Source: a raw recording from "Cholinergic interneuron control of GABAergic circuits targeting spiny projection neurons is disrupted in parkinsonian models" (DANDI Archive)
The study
Cholinergic interneurons release acetylcholine in the striatum, where it acts on GABAergic interneurons that regulate spiny projection neurons. The authors compare this circuit in control and Parkinson's-model mice.

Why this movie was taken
It is one of many repeated trials in several fields, slices and mice, collected to measure electrically evoked acetylcholine release. It was not chosen for what it shows and may be uneventful. This is a Parkinson's-model mouse (keyword: dopamine depletion), mouse 1, slice 3, field 1, trial 2; the caption names no drug. Live 280 µm sagittal slice, two-photon imaging of GRAB-ACh3.0, a membrane sensor that brightens when it binds extracellular acetylcholine. Left: fluorescence, fixed contrast. Right: dF/F against the 3 s before the pulse, -20% (black) to +150% (white). The field is a disc 50 µm across (0.13 µm per displayed pixel); black corners and central dot are unscanned. 234 frames over 11.97 s, about 0.05 s apart. A single electrical pulse is logged at 4.95 s, from a bipolar electrode outside the field. Frames are smoothed over three and spatially, more on the right; fine flicker is photon noise. Motion and bleaching are uncorrected.

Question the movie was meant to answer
Does the acetylcholine signal change after a single pulse, and if so when, where, how much and for how long?

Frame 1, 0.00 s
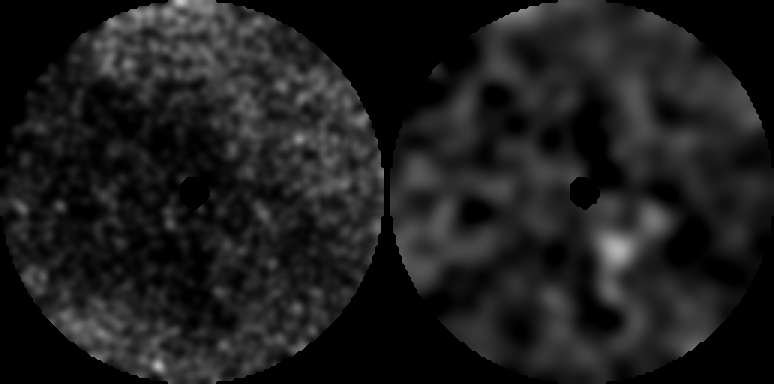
The striatal neuropil here is at rest, about 5 s before the pulse, with no field-wide acetylcholine signal above baseline. Cholinergic interneurons are a small share of striatal neurons, but their dense axons supply most of the local acetylcholine. Many fire spontaneously in slices, so some basal release is likely. Acetylcholinesterase normally clears the transmitter quickly. While present, it excites some GABAergic interneurons through nicotinic receptors, and these in turn inhibit spiny projection neurons; muscarinic receptors add slower modulation.

GRAB-ACh3.0, built on a muscarinic receptor, sits in cell membranes and reports the acetylcholine reaching them. The single pulse should excite local axons, including cholinergic ones, so the signal will reflect release, clearance and the sensor's own kinetics. Dopamine loss may alter this by relieving D2-receptor inhibition of cholinergic cells, though one trial cannot test that.

Sensor-bearing membrane is uneven: grainy, brighter neuropil borders a broad dim zone, probably cell bodies or a fibre bundle with little sensor. The dF/F map is mostly near zero. Its one brighter patch, a few micrometres wide, lies in or beside dim tissue, where few photons inflate ratios, so I would not call it spontaneous release unless it persists or recurs.

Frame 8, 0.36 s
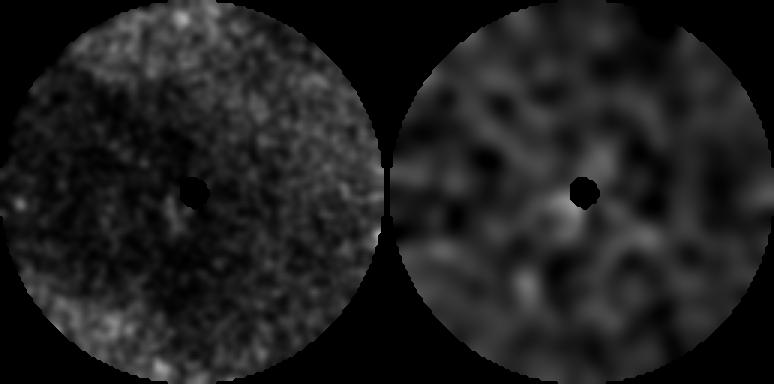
The tissue stays at rest, still more than 4 s before the pulse, and acetylcholine does not rise detectably across the field. The bright patch at the start is largely gone by the next frame. Transmitter from a single striatal release site is thought to thin out mainly by diffusion, within micrometres and tens of milliseconds, while acetylcholinesterase governs the wider, later pool (model in PMC8878708). A real event could therefore be brief, but sensor-bound transmitter would probably fade over more than one frame, so photon noise in dim tissue is the better explanation. The faint patches now near the centre also lie in dim tissue and deserve the same caution.

Tonic release from spontaneously active cholinergic axons may well continue, but a steady level would be absorbed into the baseline and is invisible in dF/F. The anatomy holds: sensor-rich neuropil surrounds the dim zone, which spans more than 20 µm, wider than a typical spiny neuron's soma, so a fibre bundle or several cell bodies are plausible. A short, persistent streak within it is probably a sensor-bearing process.

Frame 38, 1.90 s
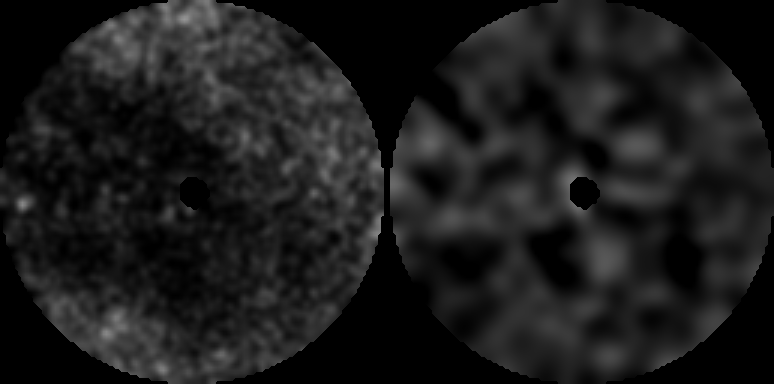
The striatal neuropil remains at rest, about 3 s before the pulse, with no sign of a coordinated acetylcholine release. Brief rises in dF/F appear at different places from one sampled moment to the next, mostly in the sensor-poor zone, and none spreads or fades gradually as a sensor-bound transmitter signal should. They still look like photon noise. These frames precede the 3 s baseline window, yet the map sits within a few per cent of zero, so resting fluorescence is drifting down only slightly toward that window, as mild bleaching would do.

Cholinergic interneurons in slices often fire at a few spikes per second, so some axons here have probably fired meanwhile. Unsynchronised release from scattered sites could easily stay below this noise, so a flat trace does not mean silent axons.

A small bright point in the dim tissue recurs in place, probably sensor-bearing membrane or autofluorescent material. The short curved streak also persists, well above the surrounding zone when averaged over about half a second, and only its outline flickers; it is probably a sensor-bearing process.

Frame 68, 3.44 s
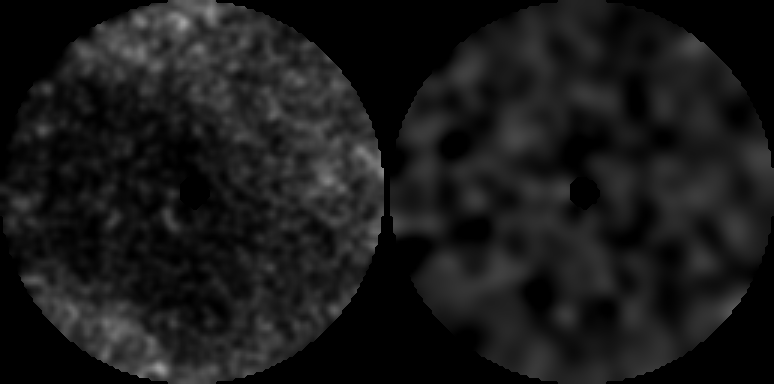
The striatal neuropil is still at rest, about 1.5 s before the pulse, and acetylcholine shows no rise that spreads or outlasts the flicker. These frames now fall within the baseline window, so dF/F must average near zero here and a steady acetylcholine level would be hidden; only a transient could stand out. A synchronous discharge of many cholinergic axons should have lifted the sensor-rich neuropil together and decayed over several frames, and none did. Independent firing of pacemaking interneurons, each adding a small, quickly hydrolysed amount, remains compatible with this quiet.

The short curved streak in the sensor-poor zone stays in the same place through this interval, as expected of a real structure, probably a sensor-bearing process or membrane edge. It and the neuropil borders hold position, so tissue drift is small and should not mimic a response to the pulse.

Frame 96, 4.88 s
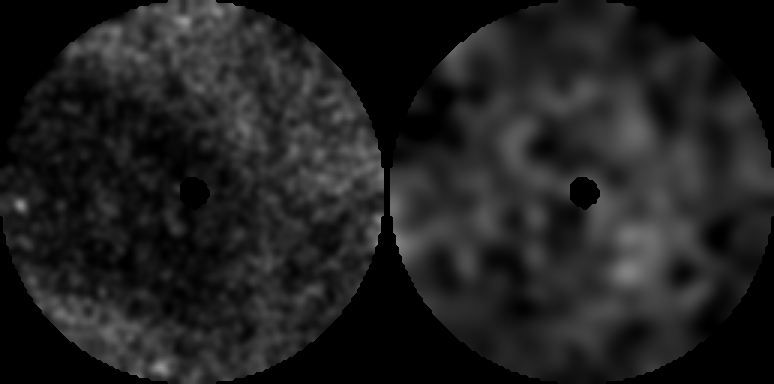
The striatal neuropil stays at rest until the last moments before the pulse, with no sustained acetylcholine transient. Raised patches near the centre at 3.90 and 4.16 s do not persist in place or spread, so they fit photon noise better than release from a cholinergic axon.

At 4.88 s dF/F is about 20 to 25% higher in neuropil within roughly 15 µm of the centre, while the outer neuropil stays within a few per cent of baseline. Acetylcholine cannot respond before the 4.95 s pulse, but the three-frame smoothing brings in light from the next frame, during which the pulse falls. The same small, centre-restricted rise precedes the pulse in other recordings of this study, including one from a control mouse, so it is most likely evoked signal smeared backward in time rather than spontaneous release.

A bright point at the edge of the sensor-poor zone holds its place through most of this interval without a lasting dF/F rise, so it is probably fixed sensor-bearing membrane or autofluorescent material rather than a release site.

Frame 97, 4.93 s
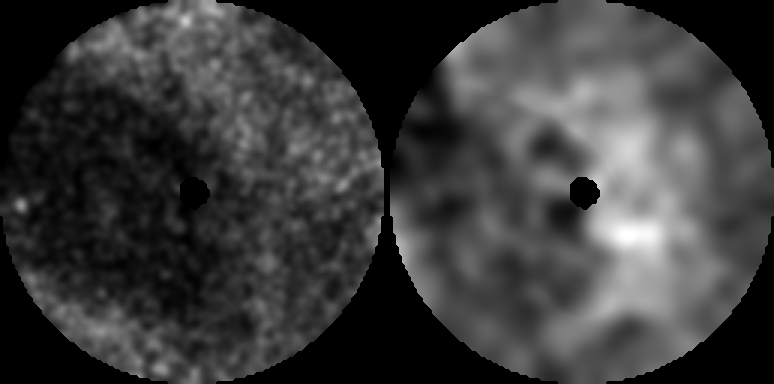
Cholinergic axons appear to have discharged together, and acetylcholine is now reaching GRAB-ACh3.0 across much of the sensor-rich neuropil. The rise, averaging about +50% in neuropil, coincides with the 4.95 s pulse and far exceeds the earlier flicker, in both raw fluorescence and dF/F. Such speed fits direct electrical excitation of axons and vesicle release, although temporal smoothing prevents an exact latency.

The response looks uneven. It is strongest in neuropil beside the centre, bordering the sensor-poor zone, where one patch about 8 µm wide nears the top of the scale, and weaker in outer neuropil in every direction, near +35%. Denser release sites need not explain this: other recordings of this study, including a control in different tissue, also brighten centre-first in this frame, so the centre is probably sampled later in each scan than the rim and caught more of the response. The band's low resting fluorescence also makes its ratio noisy.

Most of the sensor-poor zone changes less, near +30%; with little sensor there, acetylcholine could go unseen. Whether this is the peak remains open.

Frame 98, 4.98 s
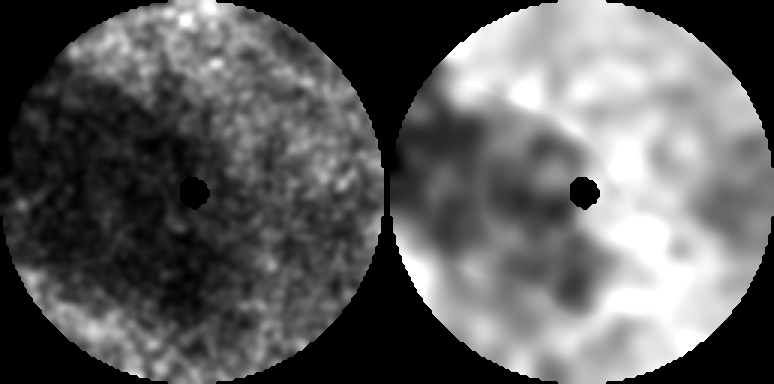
The evoked acetylcholine signal is still growing and now fills nearly all the sensor-rich neuropil, averaging about +110%. Patches along the border of the sensor-poor zone reach the +150% limit, so their size on the ratio map is hidden. The outer neuropil, which trailed at 4.93 s, has nearly caught up with the central band, as expected if the earlier gradient came mainly from when each part of the disc was scanned.

Neuropil at the same distance from the centre, on opposite sides of the sensor-poor zone, responds together. That favours near-synchronous release from many cholinergic axon sites over diffusion from one source, because acetylcholine is expected to fall steeply within micrometres of a release site (model in PMC8878708). Release itself may already be over: the continued climb probably includes GRAB-ACh3.0 still binding and changing shape, plus temporal smoothing.

The sensor-poor zone changes much less, and its edge is now sharply outlined, as expected if it is a fibre bundle or cell bodies with little sensor. The neuropil at the far side from this zone also stays weaker, near +75 to 90%, perhaps from sparser release or a different sensor state.

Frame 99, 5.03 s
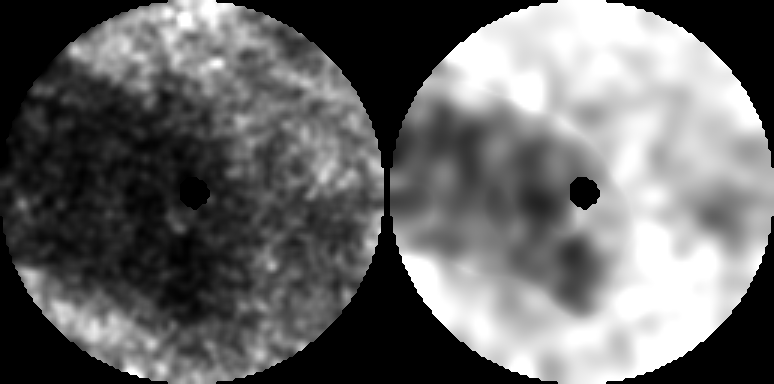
The evoked acetylcholine signal is still rising about 80 ms after the pulse, to roughly +130% averaged over the sensor-rich neuropil, and the gain is now mainly in outer tissue. GRAB-ACh3.0 brightens further in the upper neuropil, to about +140%, and below the sensor-poor zone, to about +135%, while the band beside the centre has levelled off or dipped slightly. Part of that difference is probably scan timing, with the centre sampled at a later moment of each frame and so nearer its decline. The two large outer regions peak at almost the same height, so neither shows clearly denser release.

The far neuropil has risen but still peaks lower, near +100%, and one patch several micrometres wide within it reaches only about +60%. That patch has ordinary resting brightness, so it does not simply lack sensor; weaker local release or less responsive membrane could explain it.

The sensor-poor zone keeps its shape and rises to about +50% of its own low baseline, without filling in from its edges. Sparse sensor-bearing membrane, or light from neighbouring neuropil, probably accounts for this. Net decay from transmitter clearance and sensor unbinding is not yet evident across the field.

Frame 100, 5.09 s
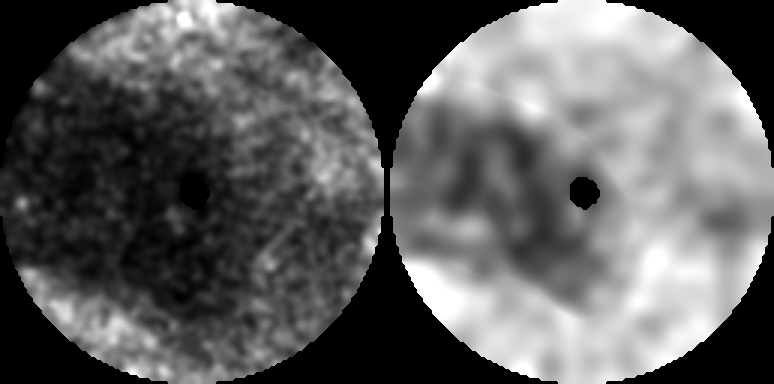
Acetylcholine signalling has passed its peak, and net decay has begun across most of the sensor-rich neuropil about 140 ms after the pulse. GRAB-ACh3.0 falls from roughly +130% to +112% on average: to about +115 to 120% in the upper neuropil and about +100% in the band beside the centre, with a matching dimming in raw fluorescence. Because separate regions fall within about a frame of each other, release has probably ended, with diffusion and acetylcholinesterase removing free transmitter while the sensor lets go of what it bound. One smoothed frame pair cannot give a rate.

The fall is uneven: the central band, which peaked a frame earlier, is further down, probably partly through scan timing, whereas neuropil at the left of the area below the sensor-poor zone has barely dropped, from about +126 to +122%. A few border patches still sit at the display limit. The weak far patch remains weak, so a local difference in release or sensor is more plausible than delay. The sensor-poor zone still does not fill in, giving no sign of acetylcholine spreading into it.

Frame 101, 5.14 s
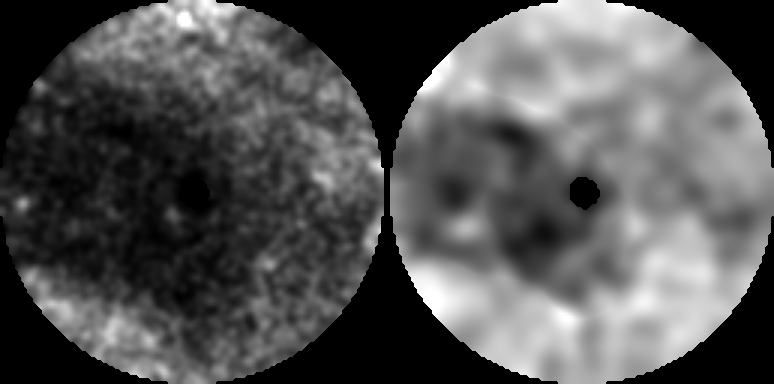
Acetylcholine signalling keeps declining about 190 ms after the pulse, which supports the earlier reading that net decay had begun. GRAB-ACh3.0 falls from about +112% to +94% averaged over the sensor-rich neuropil, to roughly +95 to 100% in the upper neuropil and +80% on the far side. The neuropil below the sensor-poor zone now dims too, but holds near +108%. Its peak was no larger than that of the upper neuropil, so it is falling slightly later or more slowly. Only small patches along the zone's borders remain near the display limit.

Neuropil far apart declines together, without a moving front, as expected if transmitter is removed locally throughout the tissue. Acetylcholinesterase contributes: in striatal slices, inhibiting it prolongs electrically evoked GRAB-ACh3.0 signals (PMC13449880). Sensor unbinding may also hold the visible signal above free acetylcholine. No second rise appears, giving no sign so far that the pulse set off repeated synchronous firing.

The weak far patch stays weak at about +50%. Spots inside the sensor-poor zone shift as its low-photon noise would, and the zone does not fill in.

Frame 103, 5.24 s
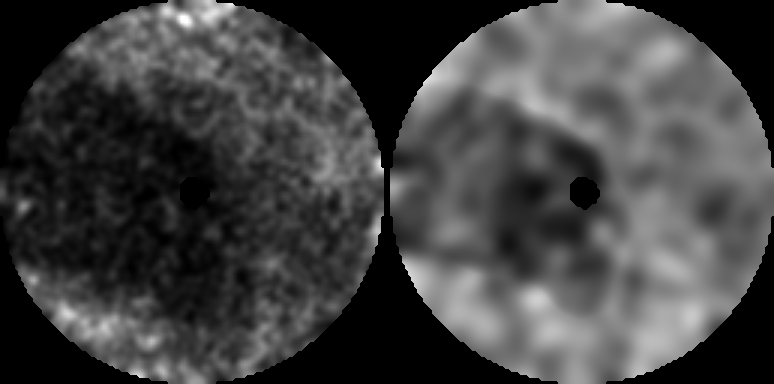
Acetylcholine signalling keeps falling about 290 ms after the pulse, with no second rise to suggest renewed synchronous firing. GRAB-ACh3.0 averages about +64% in the sensor-rich neuropil, half its peak: roughly +65% in the upper neuropil, +50 to 55% on the far side and +75% below the sensor-poor zone. The lower area has kept about 57% of its peak against 46% in the upper neuropil, so the difference is modestly slower decline rather than a larger response or saturation.

The fall that began at 5.09 s has continued over several frames, so it is real. It fits a brief acetylcholine pulse cleared by diffusion and acetylcholinesterase, with sensor unbinding perhaps limiting what we see.

The sensor-poor zone has dimmed along with its surroundings, to about +30%. Acetylcholine slowly diffusing inward should have produced a delayed rise, so sparse membrane or neighbouring light remains the better explanation. The weak far patch also declines, to about +30 to 40%, pointing to a smaller response there rather than a late one.

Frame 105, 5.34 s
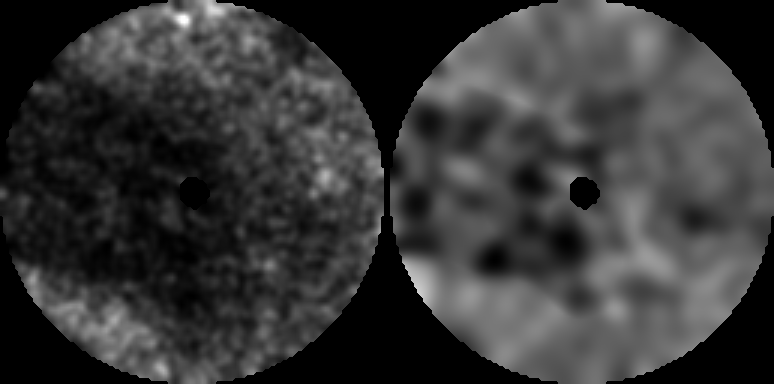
Acetylcholine signalling is still subsiding about 390 ms after the pulse, and the neuropil is becoming more uniform as it does. GRAB-ACh3.0 falls from about +65% to +48% in the upper neuropil, to about +40% on the far side, and from about +75% to +55% below the sensor-poor zone. The lower area halved about 0.32 s after the pulse, against 0.27 s for the upper neuropil, although its peak was no larger. Slightly slower local clearance, or release spread over a little more time, explains that lag better than a larger initial response, but the difference is close to one frame. One small patch where the lower neuropil meets the scan edge stays near +90 to 100%, possibly reflecting local release or an edge effect.

The neuropil remains above baseline without a general second rise, so the remaining signal is probably a mixture of residual acetylcholine and transmitter still bound to sensor. The sensor-poor zone breaks into noisy spots around a small residual rise, and the weak far patch persists.

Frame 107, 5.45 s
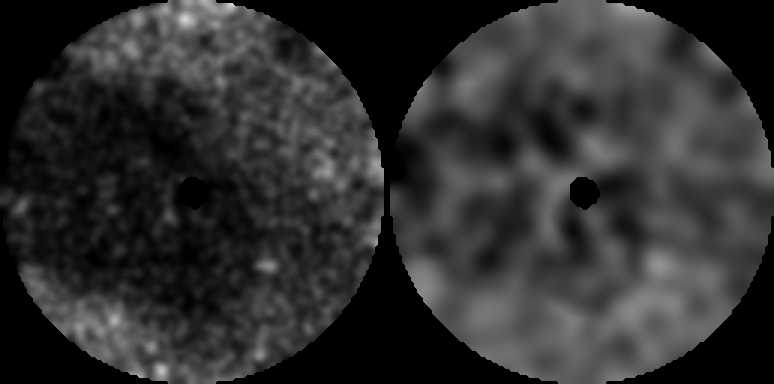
Acetylcholine signalling continues to subside about 500 ms after the pulse, and the sensor-rich neuropil is still above baseline, near +34% on average. GRAB-ACh3.0 drops to about +32 to 35% in the upper and far neuropil, and from about +55% to +45% below the sensor-poor zone. Each step is now smaller than in the first 200 ms after the peak, as expected if most free acetylcholine is gone and the remaining signal is sensor slowly letting go of what it bound. A low, continuing release from spontaneously firing axons could add to this tail, but no renewed field-wide rise shows it.

The small patch at the scan edge falls from near +95% to near +65%, approaching its neighbours, so a lasting local release site is unlikely. The weak far patch is losing its outline as the surrounding neuropil declines toward its level, which fits a smaller initial response there.

Inside the sensor-poor zone, ratios rearrange from frame to frame, with no inward spread; this remains photon noise.

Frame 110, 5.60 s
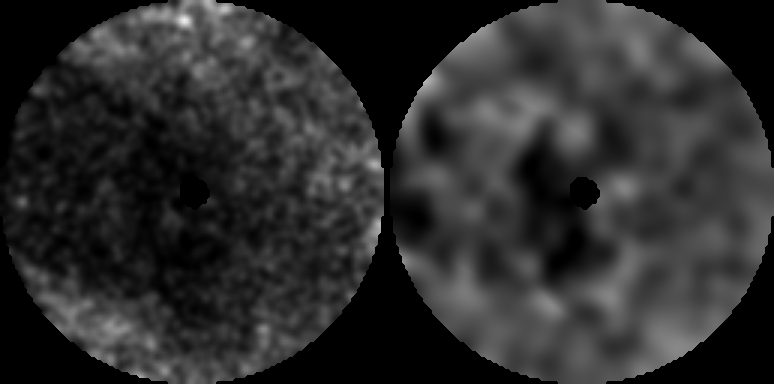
Acetylcholine signalling is now in a slow tail about 650 ms after the pulse. GRAB-ACh3.0 slips to about +30% in the upper neuropil, +25% on the far side and +35% below the sensor-poor zone, so the sensor-rich tissue has not yet returned to baseline and is now fairly even. This flattening fits free transmitter already mostly removed and sensor unbinding setting the pace, although resumed asynchronous firing of cholinergic interneurons could contribute a little.

A thin streak in the lower neuropil, probably a sensor-bearing process, departs from this fall: it had dropped to about +40% by 5.39 s and now reads about +55 to 70%, against +35% around it. Local release is possible but not yet separable from noise.

The weak far patch no longer stands out, which supports a smaller initial response there rather than lasting suppression.

Along the upper part of the sensor-poor zone, spots rise to around +50% or more at 5.55 to 5.60 s, while a strip near the centre falls to or below baseline. Both lie in low-photon tissue, and smoothing links neighbouring frames, so I read neither as late release, inward diffusion or a pause in tonic acetylcholine unless it persists.

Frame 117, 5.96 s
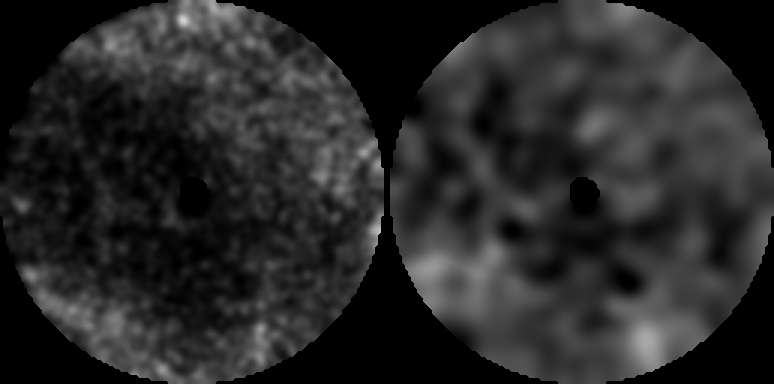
Acetylcholine signalling remains in its slow tail about 1 s after the pulse. GRAB-ACh3.0 eases to about +20 to 25% through the upper, far and lower neuropil alike, so the earlier regional lag has largely gone apart from local patches. A loss this small over 360 ms fits sensor slowly unbinding after most of the evoked transmitter has gone; low-level firing of cholinergic axons could also prolong it.

Within the sensor-poor zone, the raised area and the below-baseline strip seen at 5.60 s both dissolve by about 5.75 s, which supports photon noise over late release or a pause. The zone as a whole now sits close to baseline.

One thin streak about 6 µm long in the lower neuropil runs against the general decline: it climbs from about +50% at 5.65 s to about +80% at 5.96 s, while tissue around it reads about +30%. A rise held over so many frames exceeds smoothed photon noise, and the neuropil has not shifted sideways, so brief local acetylcholine release along a sensor-bearing process is plausible. A small local focus change could look similar. A second, weaker patch beside the lower border of the sensor-poor zone also brightens, more briefly.

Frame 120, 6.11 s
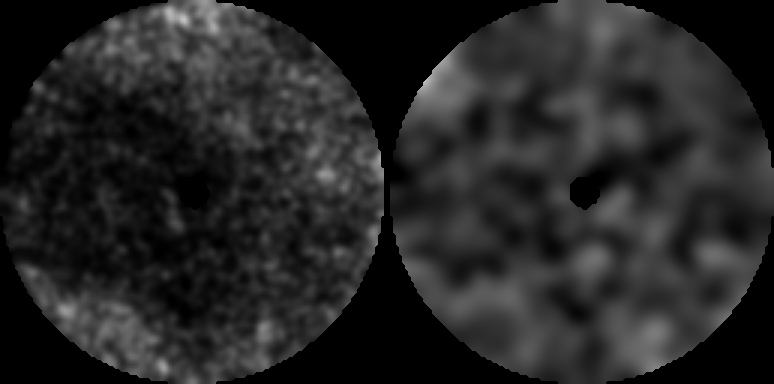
Acetylcholine signalling stays in its slow tail about 1.2 s after the pulse, now similar above and below the sensor-poor zone. GRAB-ACh3.0 holds near +20% in the upper and lower neuropil and somewhat lower, about +13%, on the far side, whose response was smaller from the start. Sensor unbinding probably sets this pace; a small contribution from ongoing cholinergic firing cannot be excluded.

The thin streak in the lower neuropil fades in place, from about +80% at 5.96 s to about +57%, still more than twice the tissue around it. It has now stayed clearly above its surroundings for about 0.6 s, far longer than three-frame smoothing would give a single noisy frame, so brief local release along that process gains support; a local focus change remains possible.

A new patch at the scan edge by the upper neuropil rises over the last two frames. It is too brief, and too close to the edge, to call release. Ratios inside the sensor-poor zone keep rearranging around a level slightly above baseline.

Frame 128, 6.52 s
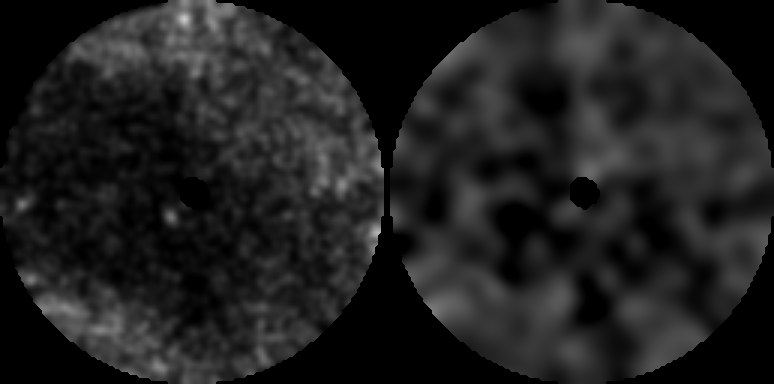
Acetylcholine signalling remains in its slow tail about 1.6 s after the pulse, with a further loss. GRAB-ACh3.0 settles near +10 to 15% in the upper, far and lower neuropil alike. The sensor-rich tissue still exceeds its pre-pulse level, while the sensor-poor zone scatters around baseline. Slow sensor unbinding remains the likeliest cause; asynchronous cholinergic firing could add a little, but no renewed field-wide rise appears.

The scan-edge patch shrinks by 6.16 s and is gone by 6.27 s, faster than the tail around it, so it was probably noise or an edge effect. The streak in the lower neuropil stays near +60% until 6.22 s and then falls to its neighbours' level by about 6.3 s, ending a local rise of roughly three quarters of a second. The curved streak in the sensor-poor zone keeps about the same brightness over this interval, although its outline flickers between elongated and compact. A general focus shift is therefore an unlikely cause, and brief release along one process remains a reasonable but unproven reading.

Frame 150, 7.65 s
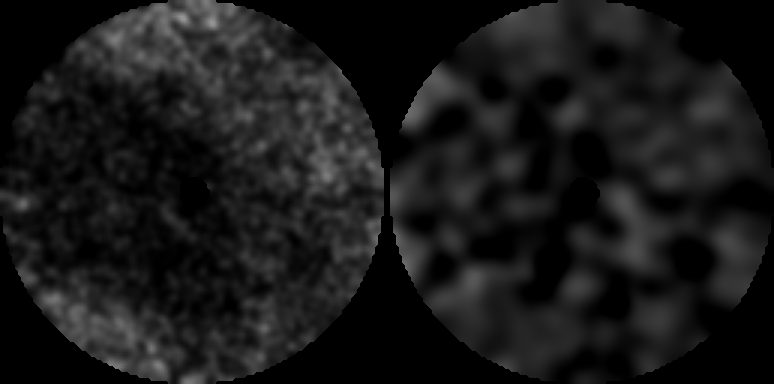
Acetylcholine signalling is back near its pre-pulse level about 2.7 s after the pulse. GRAB-ACh3.0 averages about +7% between 6.5 and 7.0 s, about +3% over the next half second, and by 7.65 s lies within a few per cent of zero in the upper, far and lower neuropil. No regional difference can now be told from noise. Sensor unbinding remains the likeliest cause of this tail, although the slight fall of resting fluorescence already seen before the pulse means bleaching probably hides a residue of one or two per cent.

No field-wide rebound or clear dip below baseline appears. A brief pause in pacemaking by cholinergic interneurons could still be hidden beneath this tail.

Patches in the sensor-poor zone, such as those at 6.88 and 7.09 s, vanish by the next sampled moment and fit photon noise. The streak there keeps switching between compact and elongated without changing much in brightness, as photon noise on a small fixed structure would do.

